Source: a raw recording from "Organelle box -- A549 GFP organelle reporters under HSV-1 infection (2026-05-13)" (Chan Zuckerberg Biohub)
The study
Live A549 human lung adenocarcinoma cells, each well carrying one GFP-tagged organelle marker, were left uninfected or given mCherry-tagged herpes simplex virus 1 (HSV-1) at MOI 3 and imaged on a spinning-disk confocal every 3 hours.

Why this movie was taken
It is one of 16 infected fields from well C4 with the EEA1 marker; 9 uninfected fields come from well D4. It was not chosen for what it shows. Four panels show the same field. Top left: GFP-EEA1 (early endosomes), a maximum projection that may not span the whole cell depth. Top right: label-free phase reconstructed from brightfield, one plane. Bottom left: viral mCherry, which fills infected cells, one plane. Bottom right: Hoechst (DNA), one plane. There are 8 frames, at 0, 3, 6, 9, 12, 15, 18 and 21 h after virus was added; 0.352 µm per pixel. Cells can move, divide or detach unseen between frames. Fluorescence is shown with gamma 0.7 and fixed contrast, and the brightest parts can saturate. Bleaching, drift and focus were not corrected. Fields of one well may overlap and are not independent replicates.

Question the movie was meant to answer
What, if anything, happens to the EEA1 signal, cell shape, nuclei and viral mCherry over 21 h after virus is added, and does it differ from uninfected cells?

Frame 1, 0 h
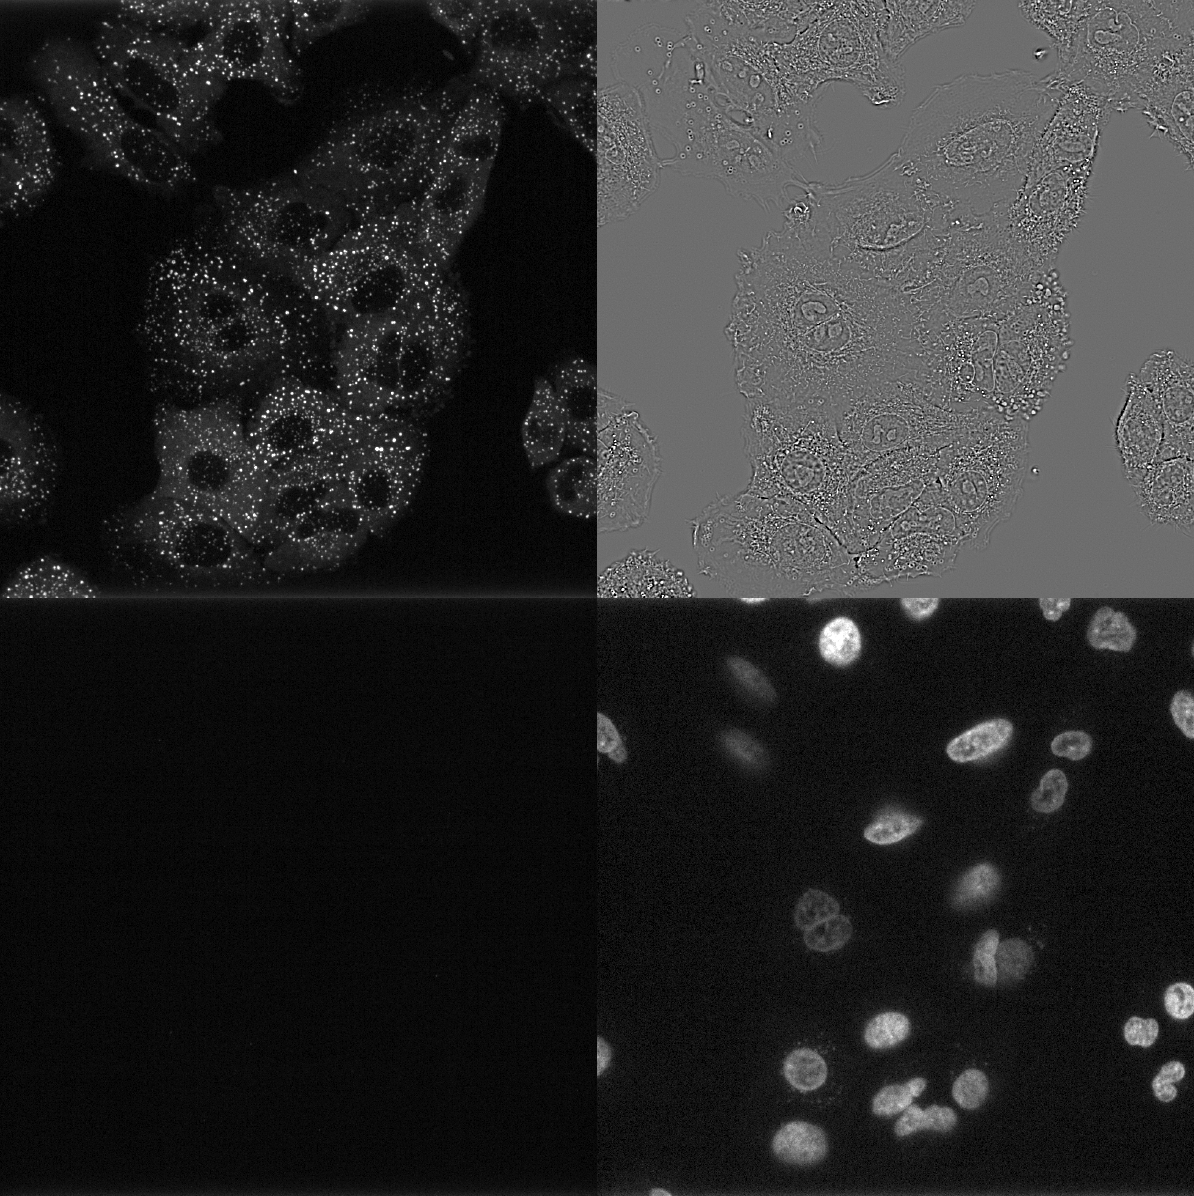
These A549 cells are lung epithelial cells whose early endosomes receive cargo from the plasma membrane and sort it for recycling or degradation. EEA1 is a long tether that binds Rab5 and the lipid PI3P on these endosomes and helps them dock and fuse; it exchanges with a cytosolic pool. Its GFP signal therefore reports both endosome number and distribution and how much EEA1 is held on membranes.

HSV-1 can enter by fusion at the surface or after endocytosis, depending on cell type. Its capsids then deliver DNA to the nucleus, where viral genes are expressed and genomes replicate. The experiment asks whether that takeover alters endosomes, nuclei and cell shape.

At 0 h the cells look essentially pre-infection. They lie flat in cohesive islands with broad, thin margins. Each holds many separate EEA1 puncta scattered through the cytoplasm, over a diffuse haze that is weak in the nuclei. Most nuclei are smooth ovals with textured chromatin, and phase shows nucleoli; a few are lobed or paired, including two touching nuclei in one large cell, so irregular nuclei predate any viral effect. A cell at the island's edge already carries clustered vesicles or blebs. Viral mCherry is undetectable, as expected before viral gene expression, though this cannot show which cells have taken up virus.

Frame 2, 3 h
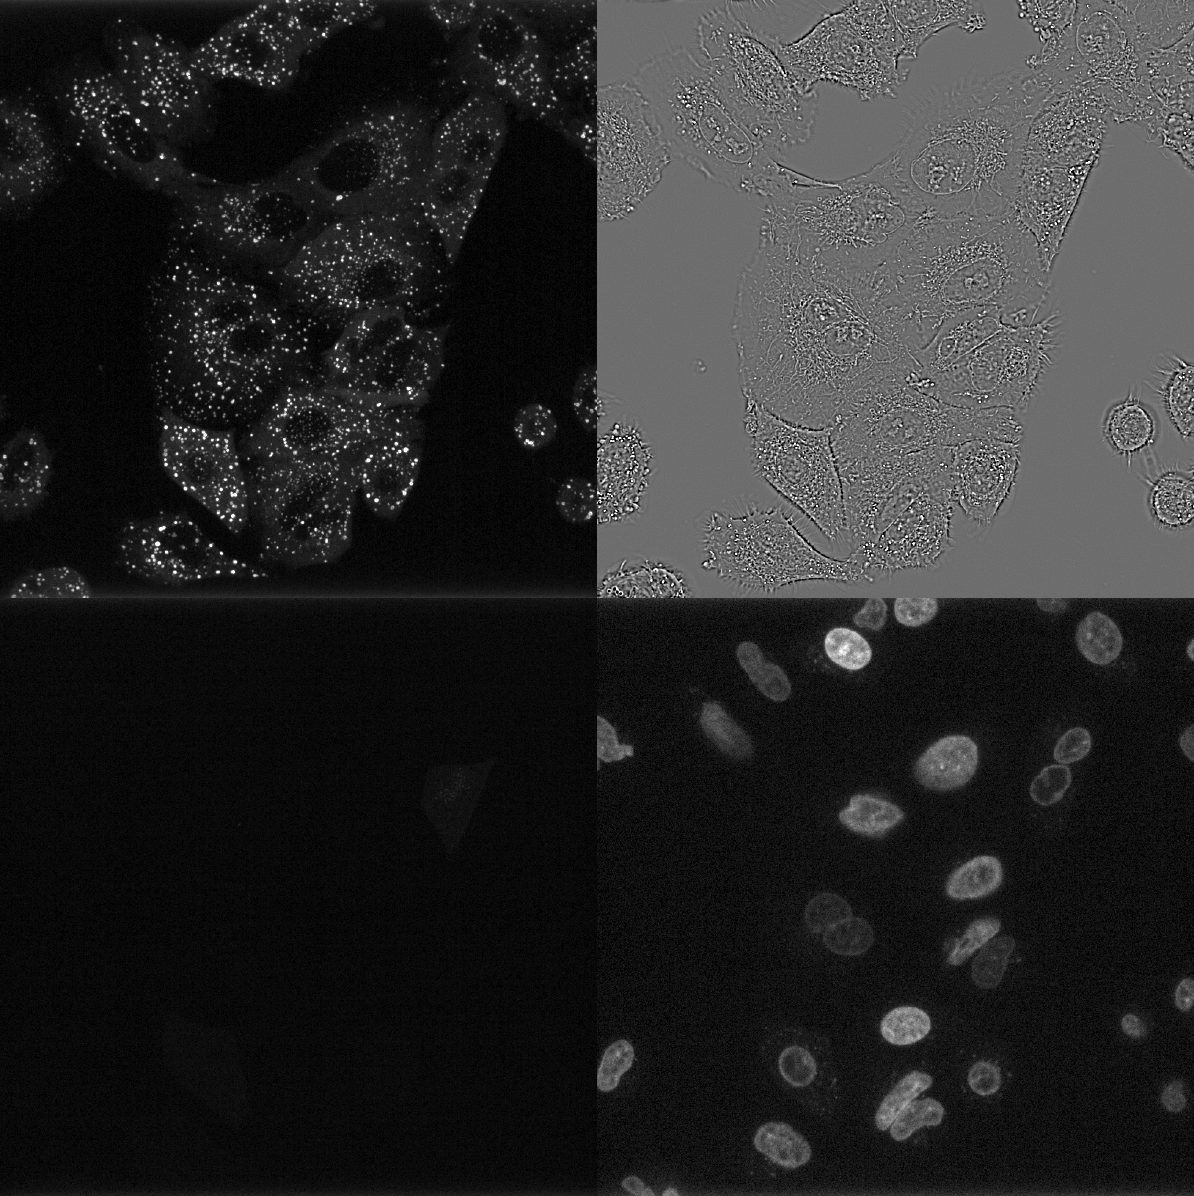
HSV-1 has begun expressing its genes in at least two cells: mCherry is just detectable in the lower tapered cell at the island's right edge and fainter in a cell at its lower left. In both, Hoechst has shifted from textured chromatin to a thin rim around a darker interior. Host chromatin is probably being pushed outward as viral replication compartments grow, as known from other HSV-1 infections, although a single optical plane can exaggerate a rim. A lower-right cell shows a similar rim with mCherry barely above background, so nuclear change may already be under way when the reporter is at its detection limit.

Some cells are losing spread area. The lower-left cells have pulled apart, and two small cells off the right edge have rounded up on spiky retraction fibres without visible mCherry. Infection, stress or rounding for division could explain this.

EEA1 stays punctate. Contracted lower cells have crowded, larger-looking puncta, probably partly from stacking in projection, but the brighter mCherry cell keeps fine, dim ones, so no consistent endosomal response appears yet.

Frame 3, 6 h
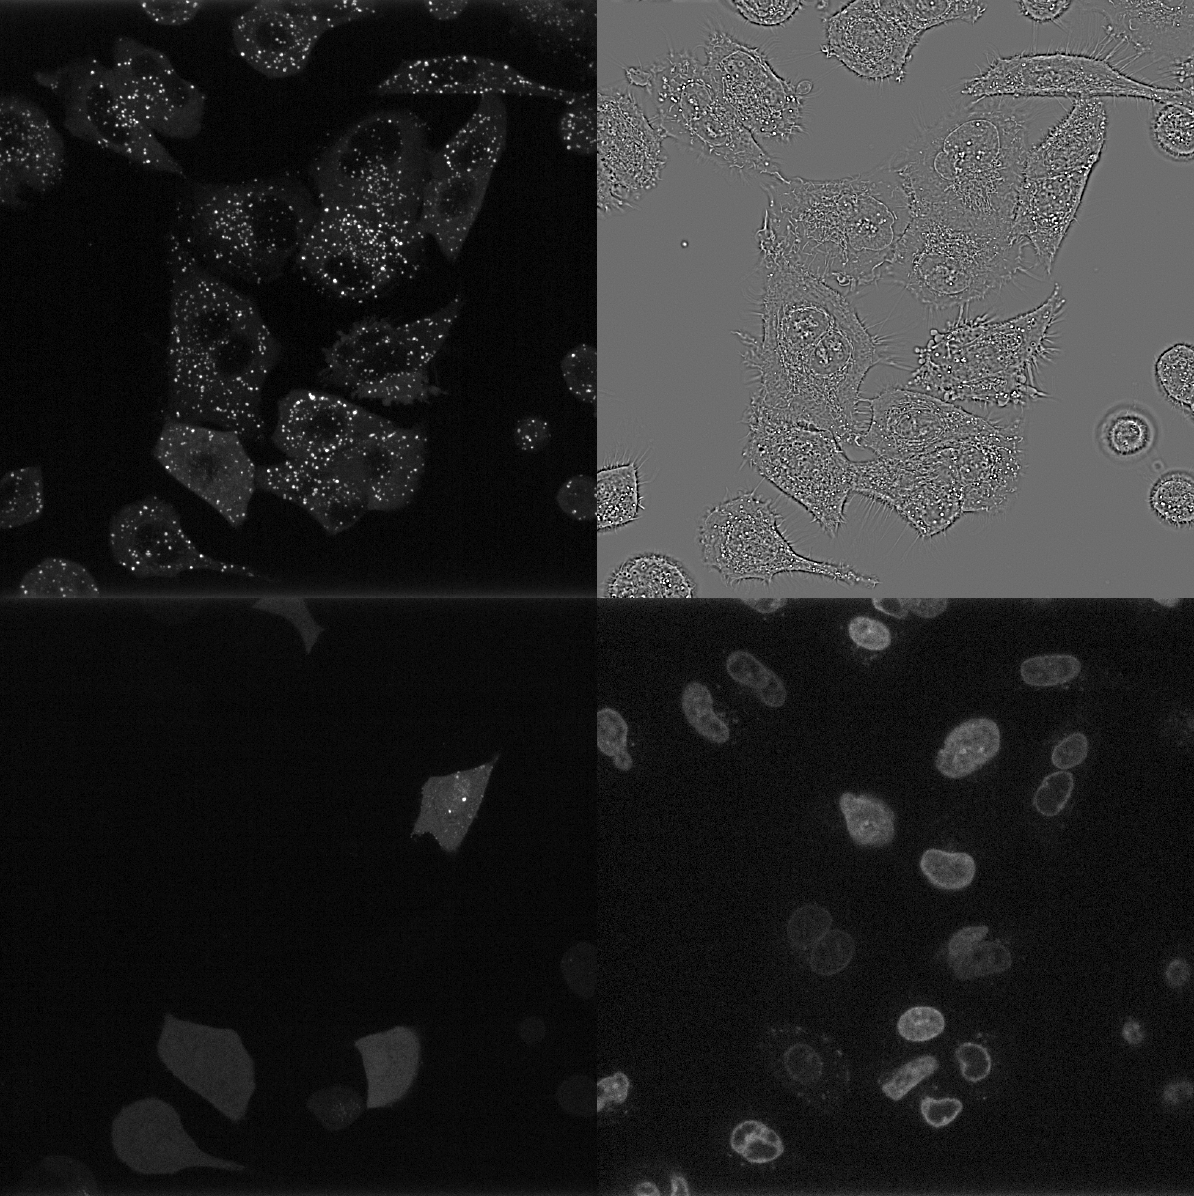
HSV-1 gene expression has spread to many more cells and strengthened in the first ones. mCherry now fills the right-edge cell, the two lower-left cells, a lower-right cell and one at the top, with fainter signal in a neighbour and in the rounded cells off the right edge. The lower-right nucleus that was rimmed at 3 h now sits in a clear mCherry cell, so its chromatin had changed while the reporter was still marginal. Its neighbour's nucleus is now rimmed too, and the tailed cell's chromatin is pushed aside around dark lobes, probably viral replication compartments.

Early infected cells are losing EEA1 from their endosomes. The lower-left polygonal cell has lost most of its large puncta, and the right-edge cell's have dimmed. The polygonal cell's diffuse haze was already there at 0 h and is no brighter, so EEA1 may be released from membranes or lost from the cell; reduced PI3P or Rab5 activity could cause release. The tailed cell keeps bright puncta, so this response is not uniform.

The island is breaking up as cells retract on fibres, including the binucleate cell and the apposed spiky cells, which are still almost free of mCherry. Uninfected fields did not break up like this, so time in culture alone is unlikely to explain it; early infection or exposure to the inoculum could.

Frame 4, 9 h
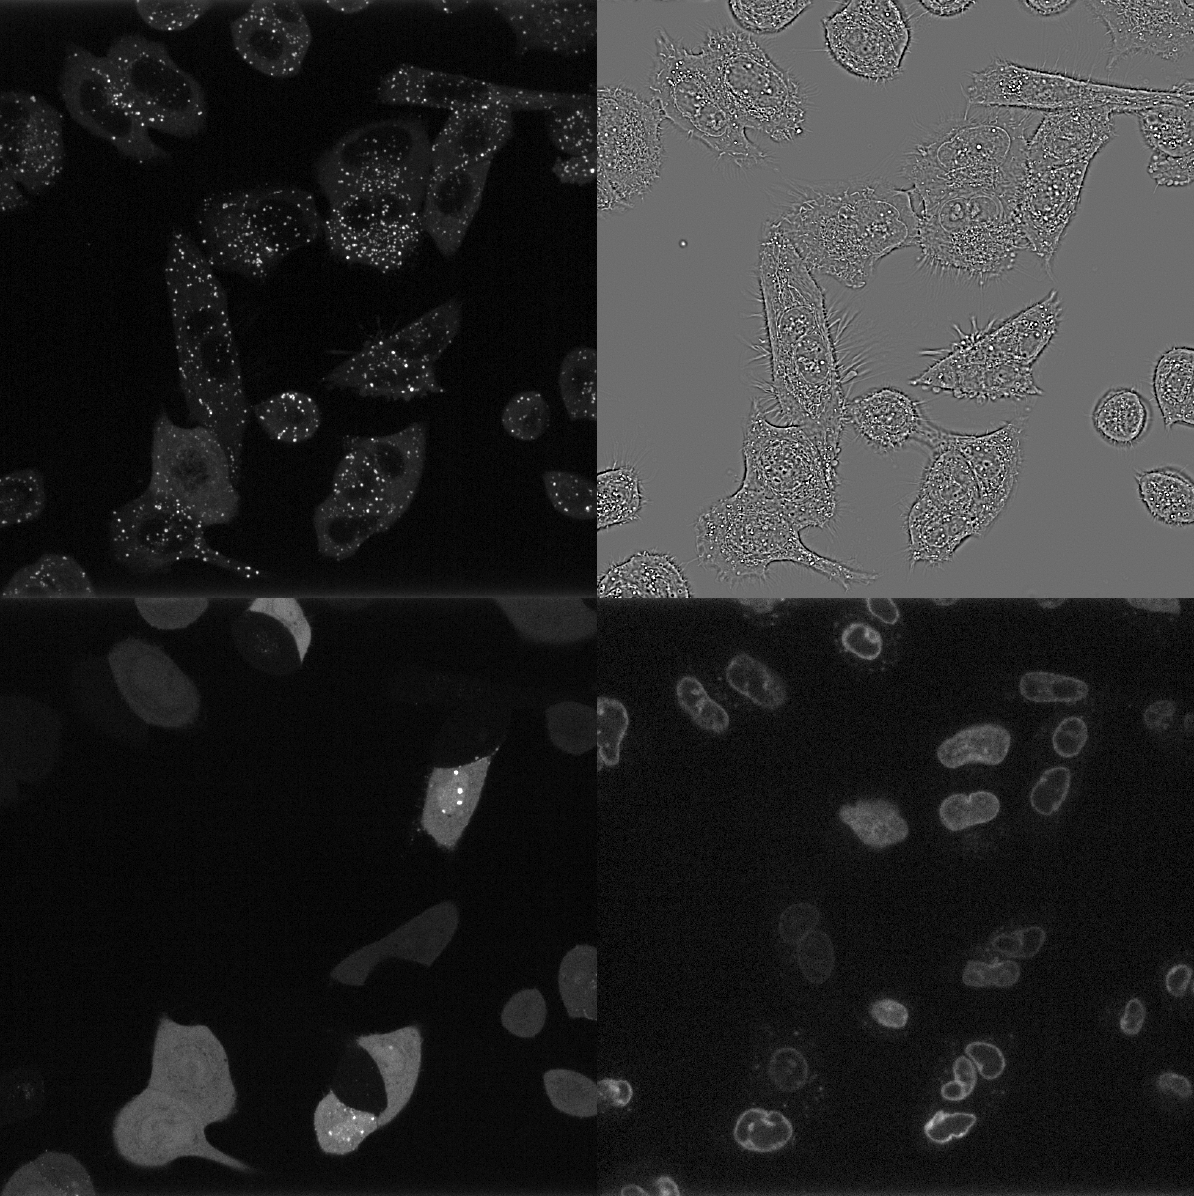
HSV-1 gene expression is both intensifying in the early cells and appearing in others, so the culture is at mixed infection stages. The lower-left and right-edge cells have brightened, while the right cell of the upper-left pair and the rounded cells off the right edge now show clear mCherry. This could reflect delayed onset or secondary spread. Of the apposed spiky cells, only one expresses mCherry. The right-edge cell's mCherry foci have enlarged and lie within or against its Hoechst rim, so in this plane they look nuclear; perhaps the reporter collects in or beside replication compartments.

Rimmed or patchy chromatin is now more common. In the lower-right group, the middle cell has turned faintly mCherry-positive between two brighter neighbours, and its nucleus, still textured at 6 h, has become lobed and rimmed in the same interval. The binucleate cell's two nuclei have smoothed, with a faint rim, while it remains without mCherry, which hints that nuclear change can come first.

EEA1 is now fading from endosomes across the field, though unevenly: bright puncta per cell area are about half the 0 h value, while uninfected fields have lost little. The lower-left polygonal cell stays hazy and the right-edge cell keeps few bright puncta, but the tailed neighbour and lower-right infected cells keep theirs. The binucleate cell has narrowed and a lower-right cell has rounded, both without evident mCherry, so contraction does not track reporter expression.

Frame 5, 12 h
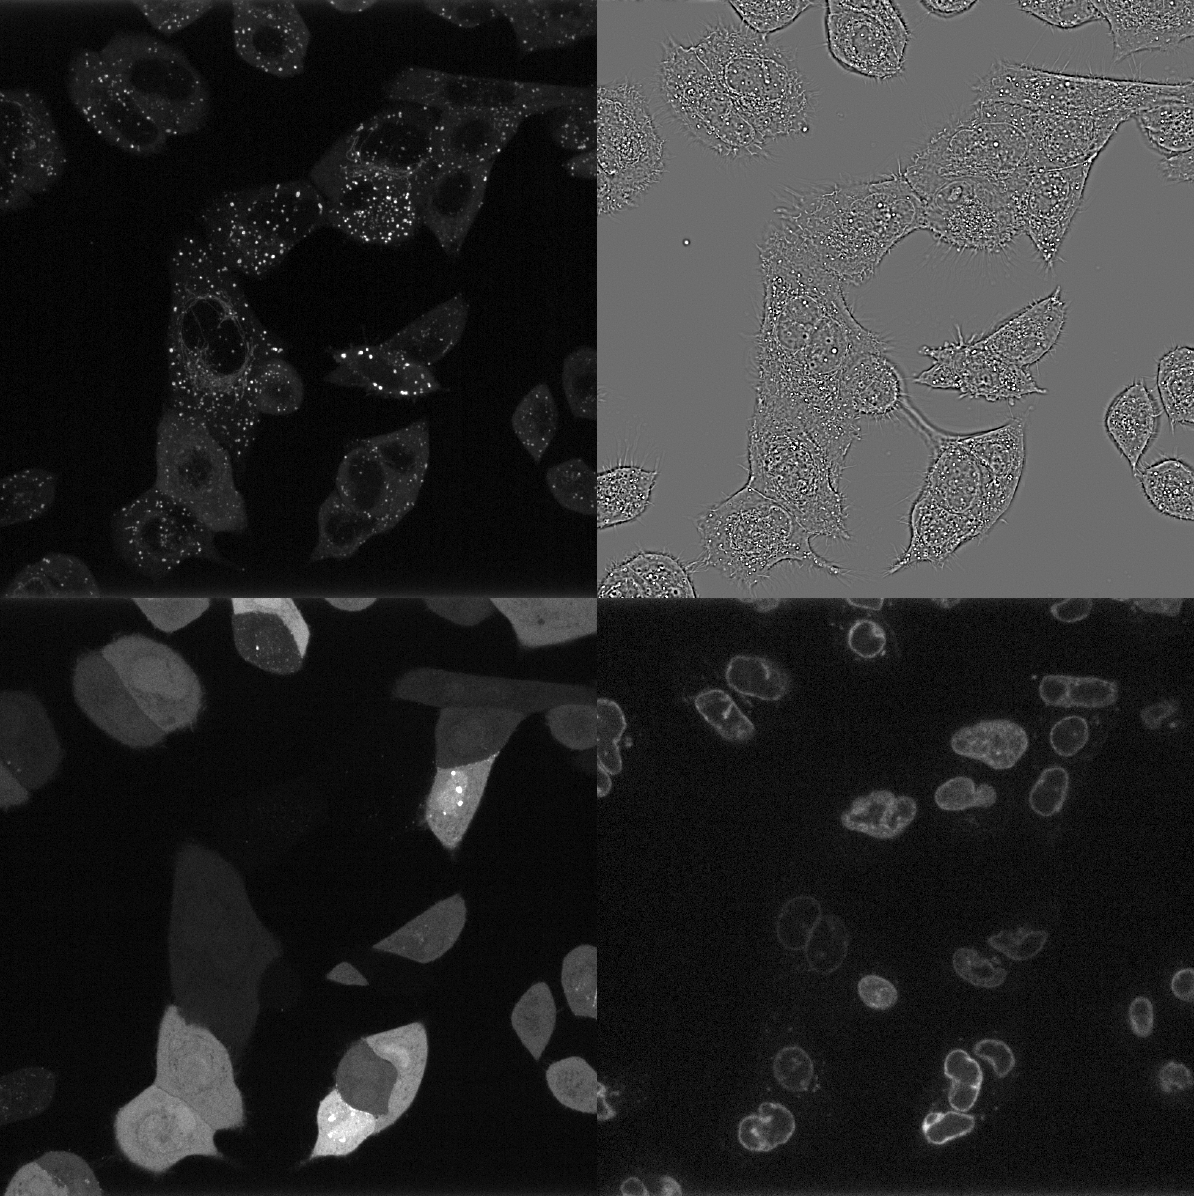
HSV-1 gene expression has now reached most of the cells, while EEA1 continues to fade from their endosomes. mCherry has newly appeared or clearly risen in the left cell of the upper-left pair, the long upper-right cell and the one below it, and faintly in the binucleate cell. The middle lower-right cell, faint at 9 h, is now plainly positive.

Puncta have faded toward haze in that lower-right trio and become sparser or finer in the long cell. The small cell beside the binucleate one also lost bright puncta, with mCherry barely detectable. Large, bright puncta persist in nearly dark cells, including two central cells with textured chromatin. EEA1 is probably leaving endosome membranes, but not in strict step with the reporter: the strongly infected, formerly tailed cell still has many puncta, though dimmer, and the left cell of the upper-left pair has gained bright ones as its mCherry rose.

The binucleate cell has re-spread, its nuclei enlarged and dimly rimmed. In it and in the large central cell, EEA1 now also traces fine lines curving around the nuclei. In other HSV-1 infections early endosomes gather beside the nucleus and microtubules form thick bundles there [PMC7948757], so these lines are probably endosomal membrane or EEA1 drawn along microtubules. A rounded right-edge cell has become spindle-shaped, so the earlier contraction was partly reversible.

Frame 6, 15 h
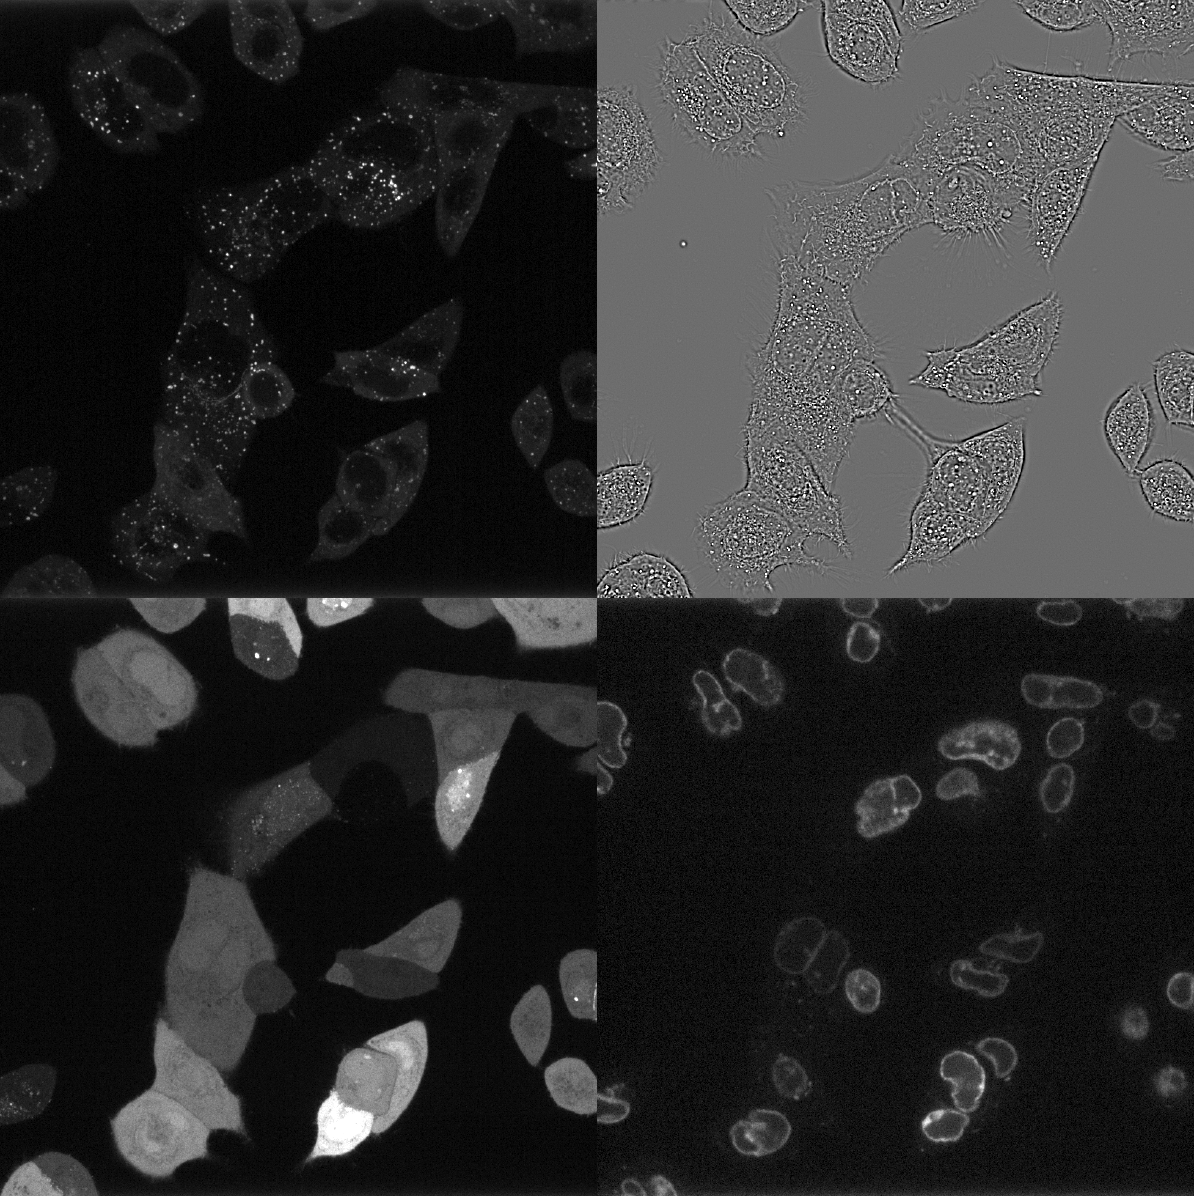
HSV-1 gene expression is reaching the last dark cells of the island, while those already infected stay attached and keep accumulating mCherry. The binucleate cell, its small neighbour and the middle lower-right cell have brightened. The left central cell now carries diffuse mCherry with fine foci, the large cell beside it is faintly positive, and the lower of the formerly spiky cells has also turned on. Only the central cell tucked below the large one remains essentially dark.

As these late cells turn on, their endosomes change: large EEA1 puncta give way to finer ones in the left central and spiky cells. The dark cell's puncta have also thinned out and gathered near its nucleus, so remodelling may precede visible reporter. The left cell of the upper-left pair still keeps bright puncta as its mCherry rises, so EEA1 loss does not simply follow reporter level. The perinuclear EEA1 lines were short-lived: they have gone from the large cell and shrunk to an arc in the binucleate cell, while a thin EEA1 ring now surrounds the small neighbour's nucleus.

The left central nucleus has developed a rimmed, hollow lobe, probably from a growing replication compartment. The spiky cell has re-spread and smoothed its edge, so infected cells can still remodel their adhesions.

